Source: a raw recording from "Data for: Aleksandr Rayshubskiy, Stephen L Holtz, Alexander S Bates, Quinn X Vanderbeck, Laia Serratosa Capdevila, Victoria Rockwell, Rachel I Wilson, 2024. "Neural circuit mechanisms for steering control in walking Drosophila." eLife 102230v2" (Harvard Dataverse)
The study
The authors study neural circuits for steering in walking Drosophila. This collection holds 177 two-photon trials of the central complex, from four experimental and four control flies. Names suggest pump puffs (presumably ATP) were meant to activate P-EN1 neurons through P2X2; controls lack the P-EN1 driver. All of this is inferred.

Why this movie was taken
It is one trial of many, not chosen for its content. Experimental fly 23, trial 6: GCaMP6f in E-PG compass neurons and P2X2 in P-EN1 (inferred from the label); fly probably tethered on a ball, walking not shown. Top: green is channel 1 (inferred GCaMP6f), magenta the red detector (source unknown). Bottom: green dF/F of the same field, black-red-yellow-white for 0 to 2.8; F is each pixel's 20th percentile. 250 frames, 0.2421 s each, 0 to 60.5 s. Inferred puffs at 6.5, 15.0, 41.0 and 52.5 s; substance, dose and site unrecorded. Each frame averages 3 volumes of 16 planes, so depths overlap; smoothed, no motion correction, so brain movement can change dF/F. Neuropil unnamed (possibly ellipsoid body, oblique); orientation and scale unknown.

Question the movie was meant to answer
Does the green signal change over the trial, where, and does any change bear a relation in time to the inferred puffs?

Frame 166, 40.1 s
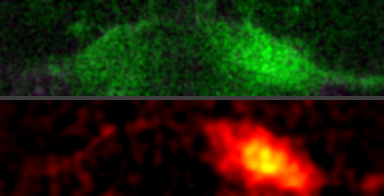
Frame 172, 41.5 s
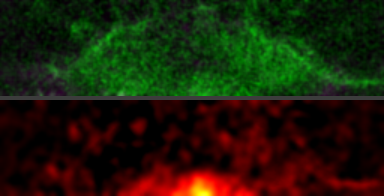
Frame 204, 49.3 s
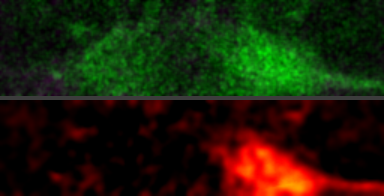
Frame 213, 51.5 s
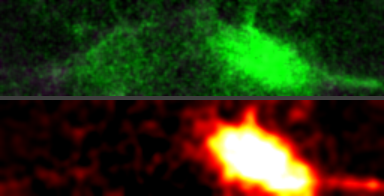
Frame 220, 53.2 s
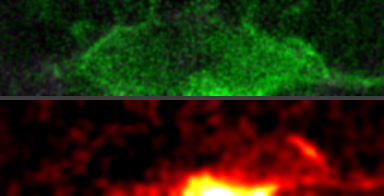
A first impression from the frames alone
The bump switches place by fading at one site and igniting at another, with no resolved slide. Seen: the process-bearing lobe collapses from about 2.5 (40.6 to 40.8 s) to near baseline by 41.5 s, and from roughly 2 (52.7 s) to 0.4 by 53.2 s, while the middle rises to 2 or more. At 53.0 s both sites are partly active. Known: in the usual model P-EN1 neurons push the bump to the neighbouring wedge, whereas strong local drive in a ring attractor can make it jump through competition. Inference: focal P-EN1 drive may here reset the bump rather than rotate it. A slide faster than one frame, or a path outside the field, would look alike. At 41.1 s the lobe is falling before the middle visibly rises, so that bump may already have been ending.

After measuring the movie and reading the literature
Puff makes the compass signal change place
After a puff meant to excite compass-steering cells in a fly's brain, the spot of activity on its inner compass goes out in one place and lights up at another within about half a second, as the source paper already reports; the movie is too slow and too cropped to say whether it jumped or slid quickly.

First, what could not be tested: this movie averages three volumes per frame and cuts the ring at its base, so the path of the bump between its two places cannot be followed. A simulation with the movie's own variation leaves the same trace for a jump and for a slide of a quarter second or less. Reset versus rotation is therefore undecided.

What is seen is real. The compass bump sits in the right lobe before the puffs at 41.0 and 52.5 s. After 41.0 s the lobe falls from 0.60 to 0.20 in one frame while the middle of the base rises from 0.38 to 1.08; after 52.5 s the lobe falls from 1.67 to 0.35 and the middle rises from 0.30 to 2.08 in two frames. Raw green agrees and the brain hardly moves.

The landing is tied to the puff. In four movies from three experimental flies, activity after 16 of 16 puffs lies at one site for each fly, with a spread of 2 to 6 pixels against 34 to 54 at random times. It moved more than 45 pixels in 12 of the 16; in the other four it was already near that site. A strong bump replaced by another is seen four times, all in fly 23. One control with a weak signal showed no such site over seven puffs, but its statistics are not usable. That the puff is ATP acting on P-EN1 cells, and that ring competition ends the old bump, is inferred, the first from the source Methods.

Several measurements count against a clean switch. In three of the four strong cases the old bump was already fading before or at the puff. At 6.5 s there was no clear old bump, and the middle had begun to rise slightly before the puff. A return without a puff in fly 17 is equally fast. Averaging alone would make a quick slide look like two half-lit places.

One further feature, in fly 23 only: in four of four events from the right lobe, the new spot starts left and drifts right, toward the old site. Fading signal at the edge may contribute.

The source paper reports the main event: P-EN1 stimulation makes the bump jump, tending to the same location on every trial, and controls rarely show it. Models already describe abrupt jumps in the fly ring. What remains is only the path, which this movie cannot give.

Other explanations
1. Slide of 0.24 s or less, or through the cropped part of the ring. For: same leftovers as a jump in simulation; ring cut at the base; Methods call the event a stimulus-locked rotation. Against: leftover at the far edge of the new site, but a simulated jump does not place it there reliably either (x interquartile 106 to 259), so this is weak. About 50%. A 0.48 s slide is less likely: its leftover sits at x 237 to 244, not seen in f172 or f219.
2. Old bump ending anyway, puff lights a new one. For: the lobe falls before or at the puff in 3 of the 4 strong cases: 41.0 s (1.33 to 1.00 by f170), fly23 t05 15.4 s (1.35 to 0.63 by 15.25 s), 47.4 s (1.59 to 0.86 by 47.21 s), and slowly before 52.5 s (2.18 to 1.67). Against: drop of 1.67 to 0.63 in one frame after 52.5 s (decay time 0.25 s; other drops 0.21 to 0.95 s). Perhaps 30% as a main contributor to the fading; it does not explain the fixed landing.
3. Experimenter timing: the source says puffs were timed by hand to maximise jumps, so starting places are not random. This can explain why strong starts recur in the right lobe, not the fixed landing.
4. Spontaneous turn: under 3% given landing at 16 of 16.
5. Movement or display: under 3% (raw green, shifts at most 2.4 px).

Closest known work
Nearest opened: PMC12279373, the source itself: same puff-locked jump to a fixed site, with controls. What is left as new is only the frame-level path, which this movie does not settle.
PMC7419142 (opened): model in which the fly bump jumps abruptly and the locust's moves gradually, with a definition of a jump; heading input to the ring rather than P-EN1 puffs.
PMC5306390 (opened): model with sliding and jumping.
PMC5440168 (opened at matching passages): notes that cue jumps reset the bump; no P-EN1 puffs found.
PMC10881393 (opened at matching passages): nothing on this.
Green et al. 2019 and 2017, Kim et al. 2017: not found in the searches, not opened; known here only as cited by the papers above.

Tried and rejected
Went against the reading, or weakened it: the leftover test failed to separate jump from short slide; the a check simulation was too clean; at 6.5 s no clear old bump and the middle rose before the puff; 3 of 16 puffs gave no large move (10, 19 and 8 px are in this group with 5 px, so 4 of 16 moved under 20 px; the count of large moves is therefore 12 of 16, and 8 of 12 outside this movie; this corrects the 13 of 16 and 9 of 12 given above); an unpuffed return in fly17 at 9.0 to 9.4 s switches as quickly (R2 0.76), so an unresolved path is not special to puffs.
Control limits: 1 movie, weak signal (landing amplitude 0.4 to 1.0), and its random-time null contained undefined values, so its p of 0.12 is not valid. The control's drift from x 237 to 163 over about 1.2 s shows a slide can be seen at this rate, but only a slow one.
First registration was mis-indexed and redone.
Averaging and projection: each frame averages 3 volumes and 16 planes, which can blur a slide of under about a quarter second into two partly lit sites, exactly the look of f171 and f219; it cannot create the puff-locked change of place itself. Smoothing and crop hide any path below the field.

